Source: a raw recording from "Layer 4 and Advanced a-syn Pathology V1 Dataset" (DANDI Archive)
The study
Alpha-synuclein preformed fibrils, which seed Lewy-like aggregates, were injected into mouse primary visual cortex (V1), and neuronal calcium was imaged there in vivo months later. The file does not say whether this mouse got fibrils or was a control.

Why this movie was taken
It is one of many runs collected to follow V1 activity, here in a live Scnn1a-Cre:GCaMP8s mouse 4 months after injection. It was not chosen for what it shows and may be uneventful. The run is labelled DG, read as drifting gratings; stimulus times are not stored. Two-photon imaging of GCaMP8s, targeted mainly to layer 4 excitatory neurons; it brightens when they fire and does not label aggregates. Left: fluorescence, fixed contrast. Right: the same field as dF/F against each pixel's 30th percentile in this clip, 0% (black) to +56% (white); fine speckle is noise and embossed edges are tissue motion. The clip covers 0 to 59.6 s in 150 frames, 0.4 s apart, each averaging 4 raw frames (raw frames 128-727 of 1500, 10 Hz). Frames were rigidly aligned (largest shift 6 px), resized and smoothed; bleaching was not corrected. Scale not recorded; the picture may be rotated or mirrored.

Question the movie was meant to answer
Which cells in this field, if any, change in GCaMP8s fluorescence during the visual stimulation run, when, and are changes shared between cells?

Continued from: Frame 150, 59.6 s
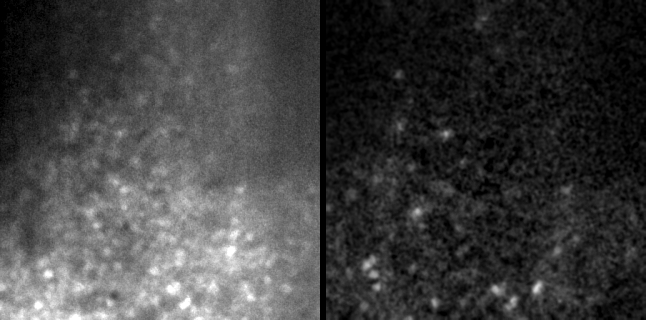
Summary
Layer 4 excitatory neurons in V1 combine thalamic input with local excitation and inhibition; spiking raises calcium, which GCaMP8s reports. Here the network works through small groups of neurons that change over seconds, on top of a field-wide signal that rises and falls about every 4 s. Shared bursts come at 2.4-4.8, 10.0, 12.8, 17.6, 26-27.2, 32-34, 45.6-46.8 and 52.4-52.8 s, separated by sparse firing. Single neurons dominate between some bursts, such as a central cell at 15-16 s and a lower-central cell at 21-22 s. Bright cells usually fade over one to a few seconds as spiking slows and calcium is cleared, while others take over. Activity also runs down: about 17-28 somata are clearly active at any moment in the first 6 s, but only about 1-10 after 24 s, and diffuse fluorescence falls by roughly 12% before levelling. Adaptation or falling arousal could explain this; bleaching and a small early change of plane may contribute.

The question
The movie answers it partly. Many scattered cells change, and some changes are shared. Separated somata brighten within about one 0.4 s frame at 2.4, 10.0, 12.8, 17.6 and 52.4 s. Some partners return: upper-field cells lit together at 17.6 s fire again at 26 s, and one rejoins a partner from 26 s at 33 s. Offsets are usually cell-specific. The most secure single-cell events hold or rise against a dimming field, as at 20.4 s (upper-left), 21.2-22.0 s (lower-central) and 49.2 s (lower-central).

The field-wide signal swings by about 11%, with its low 0.8-2.0 s after each multiple of 4 s in 13 of 15 cycles. Three of four other grating-labelled runs in this dataset show a cycle close to 4 s, and the one spontaneous run does not, so it is probably paced by the stimulus. Individual cells' onsets do not clearly follow it here. Without stimulus times, no cell's grating response or tuning can be shown, and no effect of fibrils can be judged.

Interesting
1. The field-wide lows look like the gaps between stimulus-paced neuropil responses. The tissue pattern stays unchanged in them, the swing scales with brightness rather than adding a constant, and the steepest falls reach 10-11% in 0.4 s. These argue against axial motion, screen light and slow vessel dilation as the main cause. In V1, neuropil responds to gratings more reliably than somata (PMC5519560); gratings also lower the fluorescence of calcium-insensitive GFP through blood vessels (PMC12119086), so blood may contribute. I am confident of the 4 s cycle, less so of its source. Recording the stimulus times with a calcium-insensitive red marker would decide.

2. One upper-central neuron fires at 5, 17-19, 32-34 and 52-57 s, and a central one at 32-36 and 38-40 s, each with changing partners. They could be broadly tuned, highly excitable or members of several ensembles. I am confident that the same somata return. Repeated gratings compared with grey screen would test their tuning; holographic stimulation would show whether they recruit partners.

3. Close neighbours often part ways, at 0.8, 28.4 and 38.8 s, though one lower-central pair returns together at 46.8 and 49.2 s. This fits mouse V1, where tuning is mixed but weakly clustered over about 40 micrometres (PMC4974656), or cell-specific inhibition. I am fairly sure of the divergence, not its cause. Aligning neuropil-corrected traces to grating direction, then silencing local interneurons, would test both.

